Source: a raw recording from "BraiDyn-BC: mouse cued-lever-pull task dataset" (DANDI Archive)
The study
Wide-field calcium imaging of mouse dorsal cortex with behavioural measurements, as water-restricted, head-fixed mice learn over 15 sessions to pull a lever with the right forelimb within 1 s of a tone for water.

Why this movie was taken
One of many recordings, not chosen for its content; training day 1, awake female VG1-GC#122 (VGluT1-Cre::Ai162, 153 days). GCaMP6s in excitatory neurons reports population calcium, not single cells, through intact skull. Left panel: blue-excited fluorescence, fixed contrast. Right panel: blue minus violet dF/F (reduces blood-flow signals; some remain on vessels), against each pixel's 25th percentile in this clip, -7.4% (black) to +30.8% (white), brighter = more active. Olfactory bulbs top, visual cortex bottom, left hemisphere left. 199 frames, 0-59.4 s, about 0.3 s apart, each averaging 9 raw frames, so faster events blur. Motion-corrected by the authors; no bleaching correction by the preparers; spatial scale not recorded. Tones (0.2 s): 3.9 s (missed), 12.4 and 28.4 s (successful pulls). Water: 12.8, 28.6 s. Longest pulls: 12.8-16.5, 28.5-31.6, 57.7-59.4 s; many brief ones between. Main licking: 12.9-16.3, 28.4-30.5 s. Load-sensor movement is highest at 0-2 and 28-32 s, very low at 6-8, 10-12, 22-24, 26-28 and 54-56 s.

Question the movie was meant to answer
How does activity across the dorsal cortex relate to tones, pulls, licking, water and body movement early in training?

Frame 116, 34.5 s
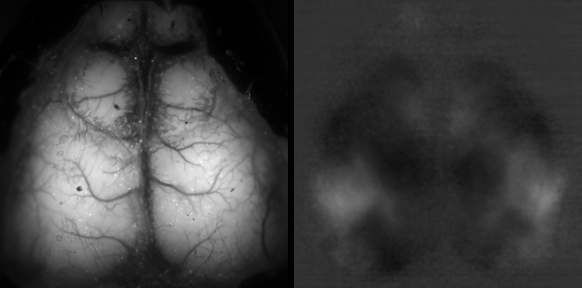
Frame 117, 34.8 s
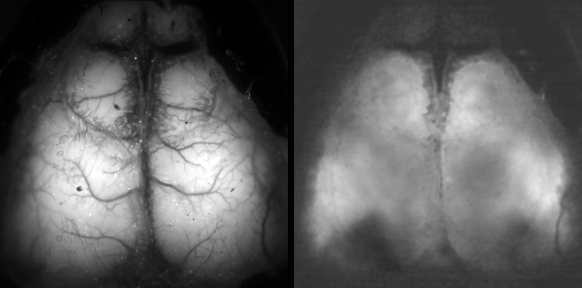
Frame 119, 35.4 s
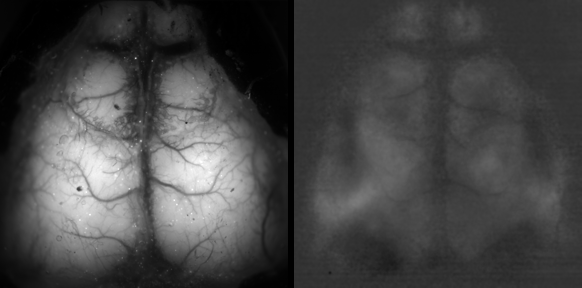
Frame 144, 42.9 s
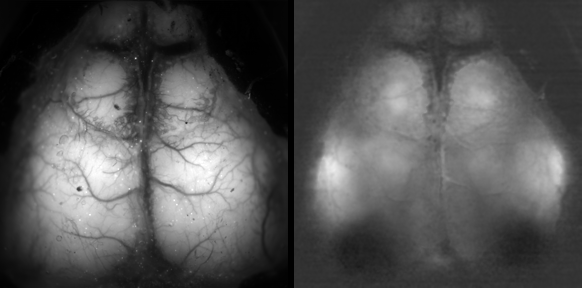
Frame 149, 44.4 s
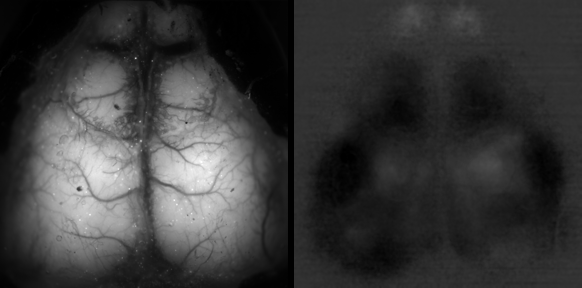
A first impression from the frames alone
Three very large, brief, bilateral frontal-lateral events that spare visual cortex and the bulbs. Seen: near-global surges at 34.8, 46.5 and 57.9 s share one map, with frontal and lateral cortex highest, limb areas lower, lateral visual areas at or below baseline and bulbs little involved. The 46.5 s event reaches the top of the display scale. Each starts with a self-paced pull, without tone or water, but most other pulls give far less. From earlier notes: uncorrected fluorescence rises similarly, and another day's recording of this mouse has similar events, some about 1 s from any logged pull or lick. Known: interictal-like events in some GCaMP6 lines have a similar map but were rare with this kind of driver (PMC5604087). Inference: vigorous whisking or arousal at pull onset, or abnormal synchrony. The movie cannot decide.

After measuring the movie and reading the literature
Brief frontal brain flashes in one mouse
In three one-minute recordings of one mouse, the front and sides of both brain hemispheres flashed briefly and very brightly 18 times, and never did so by the same measure in one clip each from three other mice; the flashes resemble abnormal seizure-like events known from some calcium-sensor mice, but without electrical recording or face video that cause is untested.

First, what is missing: no electrical recording, face video or 30 Hz frames could be used, so the cause of these events is untested.

What is seen is solid. Three times in a minute, frontal and lateral cortex of both hemispheres jump by 16-30% and 21-25% and lose most of this within 0.6 s, while lateral visual cortex stays within -4 to +4% and the bulbs rise 2-4%. Raw fluorescence rises equally, the background is flat and the image is still. Averaging nine frames can only lower and widen such events. Rewarded responses differ in shape and map (r about 0.4 with the event map). A fourth event at 42.9 s has the map (r=0.90) but is broader, so the count of three depends on the width limit.

With one criterion, this mouse has 3, 9 and 6 frontal-lateral events in its three clips, and single clips of three other mice have none. The contrast survives other thresholds, tighter width and scaling by each clip's variability at 5 MAD, though not fully at looser limits. It is also confined to frontal-lateral cortex: the visual cortex of both other awake mice shows 3 and 7 brief peaks above 14%, so speed and size alone do not mark abnormality. Day 11 repeats the map (6 of 6) and a clear amplitude gap. Day 3 does neither: 6 of 9 events have another map, most with visual cortex involved.

Gross movement does not scale the events, although limb cortex follows the load sensor in the same clips. Pulls accompany some: all three on day 1 (p=0.025), 10 of 18 overall; yet only 3 of 20 day-1 pulls have one. Whisking or a facial twitch would be invisible to this sensor.

The nearest opened paper, PMC5604087, describes LFP-confirmed epileptiform events of similar size, brevity, bilateral antero-lateral spread and rate in other GCaMP6 lines. That resemblance, with the restriction to one of four mice sampled, puts abnormal synchrony at about 50%; abrupt orofacial movement or arousal is close behind at about 43%. Modelled burst durations depend on assumed indicator kinetics and do not settle it.

The source paper says its animals showed no signs of aberrant short, large activity, citing a supplementary figure I could not open. I cannot say that statement is wrong, only that this mouse deserves a second look. If confirmed, this would be a new case of a known kind, in VGluT1-Cre;Ai162. Next: unaveraged frames with the public face and pupil video for all sessions and mice, frontal prominence-width plots, then LFP.

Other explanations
1. Normal but abrupt orofacial/whisking, twitch or arousal onset, strong in this mouse: about 43%. For: pull association on day 1, frontal plus probable whisker/face map, varying day-3 maps, brief visual peaks in other mice showing that normal activity can be fast and large, a broader same-map event at 42.9 s. Against: only 3 of 20 day-1 pulls have a counted event; three day-11 events (17.1, 23.4, 55.8 s) start 0.9-1.1 s from the nearest pull onset (the 17.1 s one falls inside a 16.2-18.1 s bout); no positive load relation; absent in the other awake clips. The load sensor (2 s means) would miss whisking.

2. A discharge that itself moves the lever: a variant of the leading explanation; order cannot be resolved at 0.3 s.

3. Greater expression or brightness simply scaling normal activity: about 3%. MAD scaling does not remove the difference at 5 MAD, but at 4 MAD #54 has one event.

4. Lamp, motion, subtraction, splice or blood-flow artefact: about 4% together. Against: flat background, <=0.04 px shift, equal raw-blue rise, no repeated frames. Violet frames were not supplied separately.

Processing: 9-frame averaging lowers and widens fast events and cannot create them; it can hide spike shape and order. The 25th-percentile baseline shifts levels but not prominence. The 1-min excerpt can bias counts: one clip per mouse for the others. The criterion was chosen after seeing the traces; the threshold checks reduce but do not remove this.

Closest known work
Nearest, opened: PMC5604087 (Steinmetz 2017). Same: brief, large, bilateral antero-lateral widefield events forming a high-prominence, short-width cluster, often absent from visual cortex. Differs: LFP-confirmed there; mainly Emx1-Cre;Ai93; Slc17a7-Cre;Camk2a-tTA;Ai93 1/5, Slc17a7-Cre;Ai95 0/7; no Ai162 in its tables; here no LFP, 0.3 s frames, partial pull association, variable map on day 3. Left as new: candidate events in one VGluT1-Cre;Ai162 mouse.
PMC12307678 (source), opened: same animals, reports no such activity.
PMC13738511, only abstract-length text available: lever-pull cortex-wide dynamics, nothing on such events.
PMC5550430 and PMC5196025, not opened: drug-induced visual-cortex interictal events; whisker motor cortex at movement initiation.
PMC6086366, a remembered lead for the Ai162 line: not in the open collection.

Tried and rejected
Lamp flash, motion, subtraction, duplication: rejected. 'Every pull does it': rejected, 3 of 20. 'Gross body movement scales it': no positive relation in two of three sessions, r=+0.15 in the main clip. 'One fixed map in all sessions': rejected, 6 of 9 day-3 events differ. 'Brief large peaks occur only in this mouse': rejected; visual cortex of both other awake mice has them, so the claim is limited to frontal-lateral cortex. 'Exactly three same-map events': rejected, 42.9 s is a broader fourth. 'Never linked to behaviour': rejected for day 1 (p=0.025, n=3). ROI run of a check used wrong right-panel columns (empty traces; rerun in 17); a check returned nothing (rerun in 37). Literature searches (e.g.) found no such report for Ai162 or this dataset.

